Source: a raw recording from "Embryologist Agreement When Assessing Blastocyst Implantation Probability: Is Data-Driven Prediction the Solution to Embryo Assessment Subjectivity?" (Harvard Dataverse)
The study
Embryologists and a model graded such videos for implantation probability, and three embryologists gave Gardner scores (a morphology grading system). There are no treatment or control groups. The grade and outcome of this embryo are not given.

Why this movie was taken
It is one recording of many, each following one embryo in culture so that its development could be assessed; it was not chosen for a particular event and may be uneventful. One living human embryo lies in a round microwell of a time-lapse incubator (EmbryoScope-type, inferred). Grey is label-free transmitted light at one focal plane, with no fluorescent marker; the large ring is the well wall. There are 353 frames, about 20 min apart (slightly uneven), from 0.2 h to 117.8 h on the instrument's clock (frame 100 = 33.2 h, 200 = 66.7 h, 300 = 100.1 h); clock zero is inferred to be insemination. Pixel size, insemination method and culture conditions are unknown; no stimulus or treatment is recorded. The source was compressed video, shrunk to 360 px, with corner labels blanked, fixed contrast and no registration. Abrupt whole-field shifts of position, focus or brightness are probably instrumental. A single plane can hide structures above or below it.

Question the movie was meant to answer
How does this embryo's appearance change over the recording, if at all, and when do any visible changes occur?

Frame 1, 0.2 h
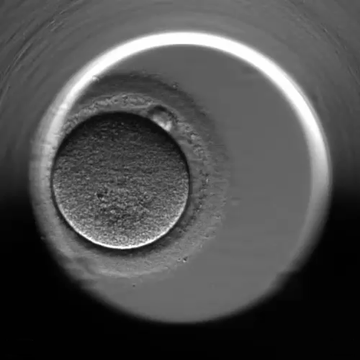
The subject is a single human egg, apparently just inseminated, still one large cell inside its zona pellucida, the glycoprotein coat that holds the early embryo together. The ooplasm carries the maternal mRNAs, proteins and mitochondria that run the first days of development. In human embryos generally, sperm entry triggers calcium oscillations that release the egg from metaphase II arrest. It then extrudes a second polar body, and two pronuclei form, meet and break down before first cleavage at roughly a day. Cleavages divide the cytoplasm without growth, the embryonic genome takes over at about the 4- to 8-cell stage, and the cells then compact and may form a fluid-filled blastocyst by day 5. The recording asks which of these steps this embryo reaches, and when.

At 0.2 h the cell is round and undivided, with evenly granular cytoplasm, a small dark inclusion and no pronucleus in this plane, as expected so soon after insemination. One small body sits between the egg surface and the zona, most likely the first polar body, which would mark a mature metaphase II egg. The absence of a cumulus mass suggests the egg was stripped, as for ICSI, though that is a guess. Fertilisation itself cannot yet be judged.

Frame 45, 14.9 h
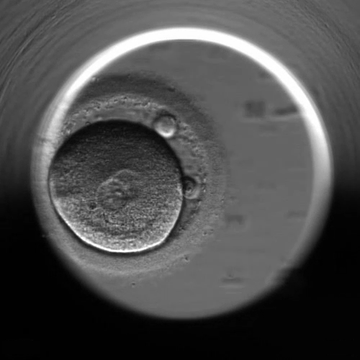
The egg has responded to sperm entry by completing meiosis and building pronuclei, so it is now a zygote. Between 2.5 and 5.2 h a second small body appears against its surface, well away from the first. This is the second polar body, carrying the discarded maternal chromatids; its separation from the first suggests that the first had shifted away from the meiotic spindle.

By 7.5 h faint nuclear outlines appear, and by 14.9 h two overlapping pronuclei lie near the centre, larger and clearer, with small internal bodies that are probably nucleolar precursors. Two pronuclei and two polar bodies support normal fertilisation, though one plane could hide a third pronucleus. In other zygotes, sperm-derived microtubules and dynein draw the pronuclei together as both genomes replicate, which probably underlies their juxtaposition here.

The cell also shrinks slightly, widening the perivitelline space, as commonly follows activation. Both pronuclear envelopes persist, so mitosis has not begun.

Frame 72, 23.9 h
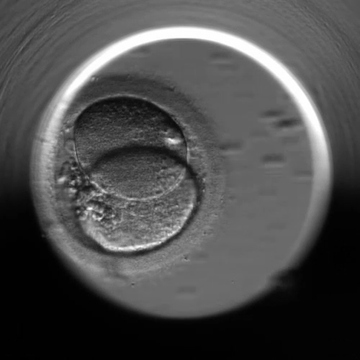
The zygote has entered and completed its first mitosis, becoming a two-cell embryo. The pronuclei stay side by side through 19.2 h, with nucleolar precursor bodies clustered near their interface. Only a trace remains at 19.6 h and none at 19.9 h, which fits envelope breakdown as CDK1-cyclin B activity rises. The cell then stays round and undivided through 22.9 h, presumably while the spindle assembles and aligns chromosomes from both parents. From about 21.9 h the second polar body loses its round shape and becomes a ruffled, broken strand, as second polar bodies sometimes do before first cleavage (PMC11989818).

By 23.3 h there are two cells, so cytokinesis took under half an hour and followed breakdown by about 3.5 h. That is somewhat early against a mean of about 27 h in one human series (PMC4074839), if clock zero really is insemination.

The two blastomeres look similar in size and overlap, so the cleavage plane is tilted to the view. No daughter nuclei are visible yet. The refractile body that appears against the upper blastomere lies where the first polar body was, so it is probably that body seen through the cell. By 23.9 h small fragments crowd the opposite end of the cleft, probably cytoplasm pinched off by an unstable cortex.

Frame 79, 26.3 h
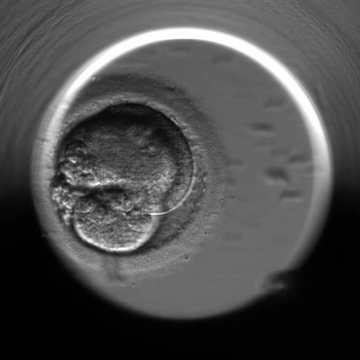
One of the two blastomeres constricts again, only about 2 to 3 h after the first cleavage, but does not clearly divide. From 24.3 to 24.9 h the cortex beside the cleft keeps blebbing, and the fragments become larger and more numerous. The lower blastomere then indents from this fragmenting side at 25.6 h. By 26.3 h a smaller rounded lobe bulges from a large mass that slides over the other blastomere until their outlines nearly coincide. The dark cleft behind the lobe reaches only about halfway across, so three separate compartments are not established.

A human blastomere usually needs roughly 10 h to replicate its DNA and divide again, so this is unlikely to be a normal second cycle. Strong cortical contraction in a still-connected cell, probably the same instability that sheds the fragments, fits the partial cleft best. Direct unequal cleavage is the main alternative: a multipolar spindle, often linked to extra centrosomes, would split one mitosis among three cells and risk missegregating chromosomes. No nuclei are clear enough to decide.

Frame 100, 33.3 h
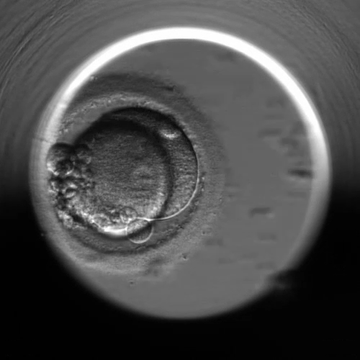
The embryo has settled into two-cell interphase. The cleft behind the lobe is already shallow at 26.6 h and nearly gone at 26.9 h, and by 27.6 h one large, smooth blastomere occupies that area, partly overlapping its sister. A still-connected cell that furrowed transiently and relaxed, as actomyosin contraction subsided, therefore fits better than direct three-way cleavage. True fusion of separated cells, or a third cell hidden out of plane, remains possible. Such reverse cleavage, by fusion or failed cytokinesis, was seen in about a quarter of biopsied human blastocysts in one series (PMC9356443).

A small nuclear outline appears in the nearer blastomere at 27.6 h. It is a clearer ring with an internal body at 28.6 h, then lies closer to the cell centre and looks broader and fainter by 29.6–33.3 h. This suggests that the nuclear envelope has re-formed and the nucleus is expanding by import, probably during DNA replication. The sister's nucleus is not certain; the refractile body over it is more likely the first polar body, lying above or below the cell.

The fragments remain rounded and unabsorbed, so that cytoplasm appears lost to the blastomeres. Neither cell divides again by 33.3 h.

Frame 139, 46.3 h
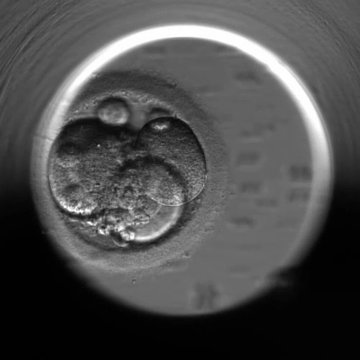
The embryo completes its second round of cleavage, with the two cells dividing about 3 h apart. The nearer, fragment-bearing blastomere keeps a faint nuclear ring until 35.6 h, then furrows at 36.0 h and is split by 36.3 h into a fragment-covered cell and a smooth one. The sister divides between 39.0 and 39.3 h, into an upper cell and a paler lower one. These divisions follow the first by about 13 and 16 h, long enough for a full cycle of DNA replication, which strengthens the two-cell interphase reading.

Four cells are therefore likely. Only three large outlines are plain from 39.6 h, because the smooth cell slides over the fragment-bearing one and the two overlap in depth. The refractile body stays beneath the zona over the upper cell through this division, as expected of a polar body outside the cells rather than an organelle inherited within them.

Fragments redistribute into the clefts as the cells rearrange, and some may be newly shed. From 42.0 to 46.3 h the cells shift only slightly, suggesting interphase. Rounded outlines in the fragment-bearing cell could be nuclei, vacuoles or overlying fragments, so multinucleation cannot be judged.

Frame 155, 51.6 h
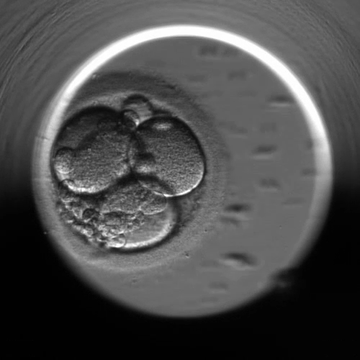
The embryo repacks its blastomeres without clearly adding a cell. They hold nearly still until about 49.0 h. Over the next 2.6 h the fragment-covered lower cell withdraws from much of its overlap with the two upper cells, which come to face each other across a sharp cleft. Changing cortical tension and adhesion probably drive this sliding. The upper cells also become rounder, and about 12 h or more after the last observed cleavage this could be rounding for the next mitosis, but no furrow is visible.

By 51.6 h the fragment-bearing upper cell shows a second curved edge inside its outline, which supports a fourth blastomere overlapping it in depth; a shading boundary was already present there, so this is not a new division. Its rounded bodies now sit at its margin, which favours blebs or fragments over the multiple nuclei considered earlier. Fragments spread along the perivitelline space, and one small body, probably a fragment, shifts into the notch between the upper cells.

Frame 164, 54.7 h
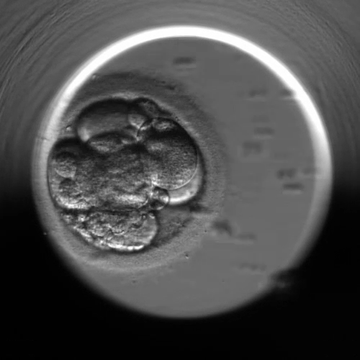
The embryo has entered its third round of cleavage, with its blastomeres dividing out of step. The fragment-bearing upper cell, or the overlapping pair there, changes shape by 52.3 h. By 52.7 h it is split by ruffled, blebbing clefts into a lateral compartment, a smooth outer one and probably a central one. The other upper cell, which lies over the refractile body, lengthens through 53.0 h, then by 53.4 h resolves into two overlapping daughters, one bulging as a smooth, pale rim. For a moment at 53.0 h the refractile body lies clear of that cell's edge, which supports a polar body outside it. The earlier rounding at 51.6 h was therefore probably pre-mitotic, and the roughly 14–16 h since second cleavage allows a full cell cycle.

The lower cell changes last: between 54.3 and 54.7 h its smooth margin draws in and a straight cleft sharpens against the central mass. This may be another furrow, or only retraction and repacking. At least five cells, probably six or more, are present, but overlap prevents a firm count. Vigorous cortical contraction probably shed the rounded bodies now in the clefts, although some may be displaced older fragments.

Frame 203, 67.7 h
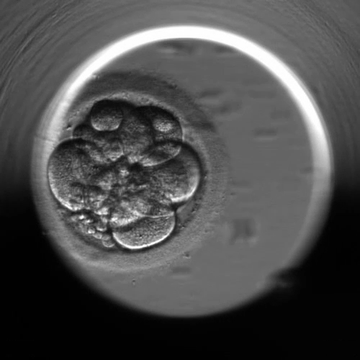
The embryo completes much of its third cleavage round, then mostly repacks its blastomeres. By 57.0 h the lower cell shows a smooth margin, while the fragments that covered it lie in a cluster beside it. A second curved edge overlaps it from about 55 h, which fits the furrow suspected at 54.7 h, though repacking remains possible. By 59.0 h a rounded, smooth blastomere has emerged from the fragment-bearing lateral compartment, perhaps another daughter.

Between 59.0 and 60.3 h the blastomeres shift abruptly: the upper cell over the refractile body slides outward across the site of the pale upper cell, which drops from view, probably hidden beneath, and a central cell becomes exposed. Changing adhesion and cortical tension could drive this, or a late division.

The arrangement then holds through 65.7 h, consistent with interphase. By 67.7 h that upper cell has lost its round outline and broadened, with a possible internal boundary; flattening or a new division would both fit. Roughly six to eight cells seem likely, but overlap prevents a count. The outer clefts stay deep, so the embryo has not compacted.

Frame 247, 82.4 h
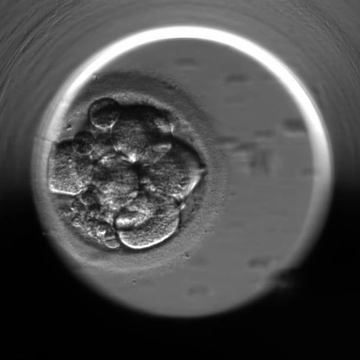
The embryo spends about 12 h with its blastomeres nearly fixed, then begins another cleavage round. From 67.7 to about 80 h no clear new furrow appears, suggesting prolonged interphase, though divisions out of plane could be missed. Meanwhile small rounded bodies come to protrude at the edge of the upper cells, fitting blebs, fragments or small cells pushed outward.

At 80.7 h the large lateral cell is still broad and rounded. One frame later, at 81.1 h, its place is taken by a smaller lateral cell against the zona and a rounded central one, best explained by division; the lateral cell then becomes straight-edged by 82.4 h. Retraction exposing a cell underneath is less likely at this speed. The dark disc near its inner margin probably was a fragment, since a similar body now lies outside the shortened cell.

The opposite blastomere draws to a point at the zona from about 79 h, perhaps contracting while locally anchored there. Junctions may be starting to pull cells together, but deep clefts persist and compaction is not established.

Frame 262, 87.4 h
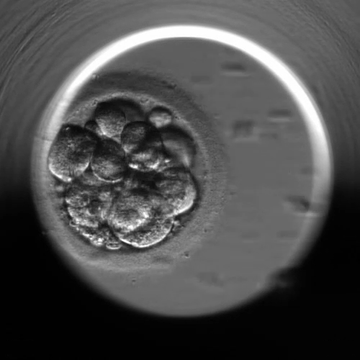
The embryo is in a burst of asynchronous cleavage, its fourth round at least in part, and is not compacting. The blastomere drawn to a point at the zona rounds up by 84.1 h, leaving a small remnant at its old contact. From 84.4 h it gives way to a rounded upper cell and a lower mass, distinct by 85.1 h and best explained by division. The point was therefore probably a local tether on a cell rounding for mitosis, as cortical tension rises, rather than early junctional pulling.

The central cell also gives way to several smaller outlines by 85.1 h, through division or repacking. An upper-central cell is round by 85.4 h, and between 86.7 and 87.4 h at least two smaller cells replace it, suggesting another division. The straight-edged lateral cell rounds by 83.1 h and looks fuller by 87.4 h, perhaps before its own mitosis or through shifting overlap.

Roughly ten or more cells now seem likely. Their distinct outlines and deep clefts suggest that adhesion has not yet overcome cortical tension. Fragments remain excluded. As the cells move aside, the refractile body is exposed beneath the zona as a round, free body the size of the first polar body, which it probably is.

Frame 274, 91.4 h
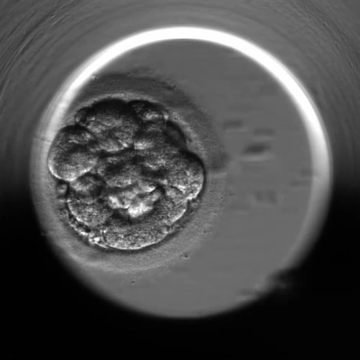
The embryo repacks after its burst of cleavage, pressing its cells closer together without yet compacting. By 88.1 h the rounded central cell has lost its separate outline against the lateral cell, and the upper cells have shifted over the small pale body beneath the zona. Through 90.1 h the arrangement changes little while interior boundaries become harder to follow, and the two upper cells stay rounded. Between 90.1 and 91.4 h these flatten somewhat into their neighbours, and the lower cells spread into a broad, smooth arc along the zona.

In other human embryos, rising actomyosin tension at the outer surface, with E-cadherin anchoring the contacts, pulls cells together in compaction; an early attempt at that could look like this. Repacking, or cells changing shape around out-of-plane divisions, would fit as well, and no furrow is certain. The rim remains lobed, most blastomeres can still be told apart, and fragments stay outside, so the embryo is not yet a morula. The bright central patch could be an intercellular gap, but it is not evidence of a blastocoel.

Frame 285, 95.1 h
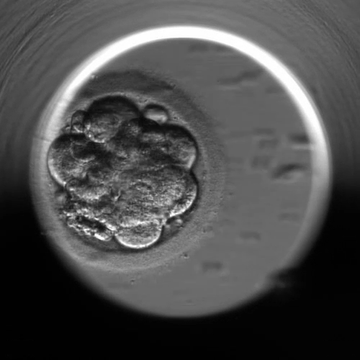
The embryo first loosens, then begins compacting on one side. Between 91.7 and 92.4 h the smooth lower arc breaks up: a large cell rounds off against the zona behind a deep, straight cleft, and by 92.7 h many blastomeres are rounded again. Division may have contributed, since rounding and a straight cleft appear within an hour, but no daughter pair can be followed with certainty.

Several central outlines remain separable at 93.7 h, but by 94.4 h most have merged into one broad, finely granular mass that persists at 95.1 h. Expanding E-cadherin contacts under outer cortical tension probably flatten these cells together; an overlapping cell or true fusion could look similar. The separate lower cell progressively shows less outside the mass, through shortening or overlap.

Compaction remains partial: upper and lateral cells still bulge, while fragments and a re-exposed pale body, probably the first polar body, stay outside. There is no blastocoel.

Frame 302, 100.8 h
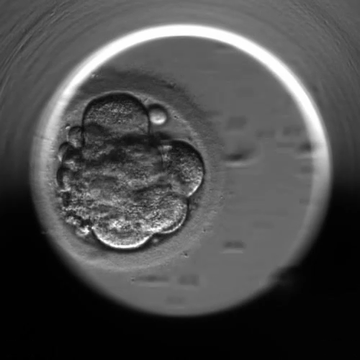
The embryo is compacting further, but only partially: a merged core draws in while several large blastomeres remain outside it. Between 95.1 and 97.8 h most remaining central outlines disappear into a broad granular mass, and the lateral cell on the fragment-bearing side retracts from the zona, leaving small rounded bodies along its margin. These could be blebs, fragments newly exposed by the retraction, or small cells. This persistence over several hours strengthens the 95.1 h reading that cell contacts are expanding, probably through E-cadherin adhesion and outer cortical tension.

From 98.8 to 100.8 h the upper cell stands out as a tall, smooth dome, its sides increasingly exposed as the neighbouring mass recedes. The opposite lateral cell also bulges beyond a deep cleft, and the lower cell broadens along the rim.

In other human embryos, partial compaction is common, and about half of morulae in one series left out or expelled cells (PMC9883889). The few excluded cells sampled from blastocysts in another study had often lost chromosomes (PMC5575028), but that cannot be judged here, and these may still join. No blastocoel is visible.

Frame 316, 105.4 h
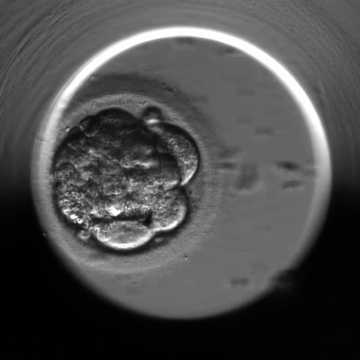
The embryo tightens its central mass and, at two sites beneath outer cells, opens what are probably its first fluid pockets. The upper domed cell, which stood outside at 100.8 h, sinks and flattens until by 105.4 h only a low bulge remains. Widening contacts and outer cortical tension may be drawing it in, although it could equally have slid out of plane, so its joining is not established. The fragment-bearing side also fills toward the zona, and its small bodies become less distinct, through flattening or overlap.

From about 104 h dark, sharp-edged gaps appear on the other sides. A cleft separates the lower cell from the core, and the opposite lateral cell becomes a crescent against the convex edge of the mass, with a smooth, grain-free space just inside that is wider at 105.4 h than at 104.8 h. A widening, texture-free space between cells best fits early fluid accumulation, driven in other embryos by trophectoderm Na⁺/K⁺-ATPase behind tight junctions; in one human series blastulation began at about 100 h (PMC4074839). A simple intercellular gap or a clear bulging cell remains possible, and there is no blastocoel yet.

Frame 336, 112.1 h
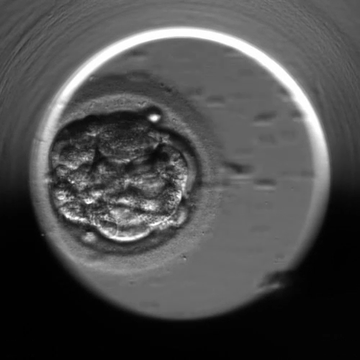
The embryo is making and losing fluid spaces before it can hold a cavity. The pocket beneath the lateral crescent cell widens until 106.1 h, narrows by 106.8 h and is gone at 107.1 h. At the same time the lateral, upper and lower cells bulge outward as lobes and the interior becomes an almost even granular mass. Loss of fluid through immature junctions, or a contraction that squeezed it out, probably explains this rapid closure, although cells sliding through the plane could contribute.

From 108.1 h dark gaps reopen between small, angular inner cells and persist to 110.8 h. Many close again by 111.1–111.5 h, then reappear by 112.1 h. The repetition, every few hours, suggests that pumping continues while sealing is incomplete.

Meanwhile the rim smooths. The opposite lateral cell changes fastest: between 107.8 and 108.8 h its granular bulge gives way to a thin, pale crescent, with granular cells just inside. It may have spread thinly, as an outer epithelial cell does, or its cytoplasm may have retracted or moved out of plane. The upper cell flattens to a low contour by 111.1 h, and the lower cells sink into the outline, probably under cortical tension. Fragments remain outside.

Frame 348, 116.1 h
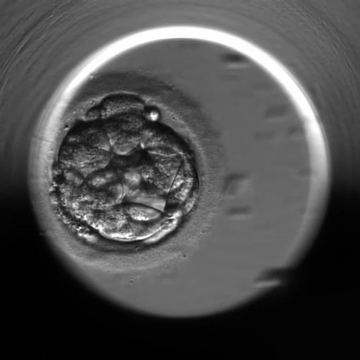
The embryo is now cavitating: it opens fluid spaces between its cells, loses most of them abruptly, then begins to reopen them. From 112.8 h gaps spread beneath the upper cell and around two rounded central cells. By 114.8 h they have largely joined into a broad, smooth cavity bordered by peripheral cells, with a large bulge still inside. In other embryos, Na⁺/K⁺-ATPase draws in water, while tight junctions retain it and pressure opens weaker contacts.

The cavity is narrower at 115.1 h and by 115.5 h granular cells have closed over most of it. As the mass shrinks, a dome protrudes beneath the zona where the upper cell lay, beside a smaller body that was already at the rim. Leakage through immature junctions, with cortical contraction, probably caused this collapse, as in the smaller closures before it, although rotation could contribute. By 116.1 h pockets have reopened, and the dome appears continuous with a cell bulging into the largest of them. Pumping and sealing evidently continue. This is an early blastocyst at most; inner cell mass and trophectoderm cannot yet be distinguished.

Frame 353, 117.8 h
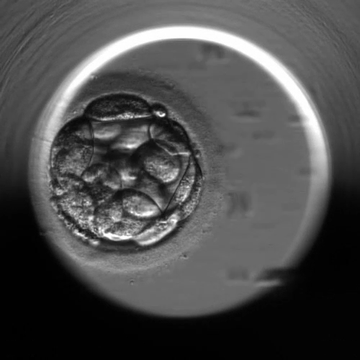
The embryo reinflates its cavity, recovering from the 115.5 h collapse within about two hours. From 116.5 h fluid pockets open beneath the upper cell and around the central cells. They widen through 117.8 h into a broad, probably connected space, and the embryo's outline broadens slightly. Renewed expansion supports the leak-and-reseal reading: ion pumping again outpaces leakage through the junctions.

The upper cell, part dome and part inward bulge at 116.5–116.8 h, becomes lens-shaped by 117.1 h, then flattens until its inner face is nearly straight. Fluid pressure and stretching between neighbours probably reshape it. It still stands proud of the rim, but it now forms part of the cavity wall.

The rounded lateral cell pulls away from the taut, thin wall beside it by 117.8 h, perhaps as contacts yield. The recording ends with an early, cavitating blastocyst: its wall cells are still thick and uneven, fragments stay outside, and no cohesive inner cell mass is identifiable.

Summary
A fertilised human egg divides without growing, then uses adhesion, cortical tension and fluid pumping to become a hollow blastocyst. This egg formed a second polar body by 4.5 h and two visible pronuclei by 14.9 h. The pronuclei faded by 19.9 h, and first cleavage fell between 22.9 and 23.3 h, with fragments shed beside the cleft by 23.9 h. An apparent third lobe at 26.3 h, behind a cleft that never clearly crossed the cell, relaxed by about 27 h, leaving two cells through 35.6 h. These divided at about 36 and 39 h, and a third, asynchronous round began at 52–54 h. A quiet interval from about 61 to 80 h preceded renewed cleavage from 81 to 87 h. Compaction began at about 94 h and stayed partial, leaving lobed cells outside a merged core at 100.8 h. Probable fluid pockets opened from 104 h, closed at 107.1 h, and partly closed again near 111 h. Larger spaces joined by 114.8 h, collapsed by 115.5 h and reopened by 117.8 h. In other embryos, Na⁺/K⁺-ATPase and tight junctions drive such cavitation; here their roles are inferred.

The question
The embryo's appearance changes greatly, from one cell at 0.2 h to an early, cavitating blastocyst at 117.8 h. The movie answers the question clearly for the main stages and partly for their details. Pronuclei (14.9 h), two cells (33.3 h), a deeply lobed multicellular cluster (82.4 h), partial compaction (100.8 h) and a cavity (117.8 h) are well supported. Pronuclear fading, the first two rounds of cleavage and the final collapse are bracketed within an hour. Exact cell counts after second cleavage, some later divisions and the onsets of compaction and cavitation are uncertain because cells overlap in one plane. Absolute timing depends on the inferred clock zero. The movie cannot establish chromosomal health, lineage identity or implantation potential.

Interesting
First, the third lobe seen at 26.3 h, nearly gone by 26.9 h, may be a furrow that failed or a contraction that relaxed. I am fairly confident that it was transient and not confident of the cause. Imaging membrane, chromatin and spindle in donated research embryos could distinguish furrow regression from cell fusion, and single-cell sequencing could test for missegregation.

Second, the upper domed cell lay outside the compacting mass at 100.8 h, yet a lens-shaped cell at its position helps line the cavity at 117.8 h. Late integration into trophectoderm is plausible, but identity through the collapse is only moderately certain. Lineage labelling with CDX2, GATA3 and junction staining could test it, and sequencing would show whether such cells are aneuploid.

Third, fluid spaces seem to open and close repeatedly, at about 107, 111 and 115 h, before the last reopening. I am fairly confident of the 115.5 h collapse, moderately confident of the 107 h closure and less so of the one near 111 h. Whether leakage or contraction starts each one is unknown. A fluorescent tracer, junction imaging and acute ATPase or myosin inhibition could separate these.

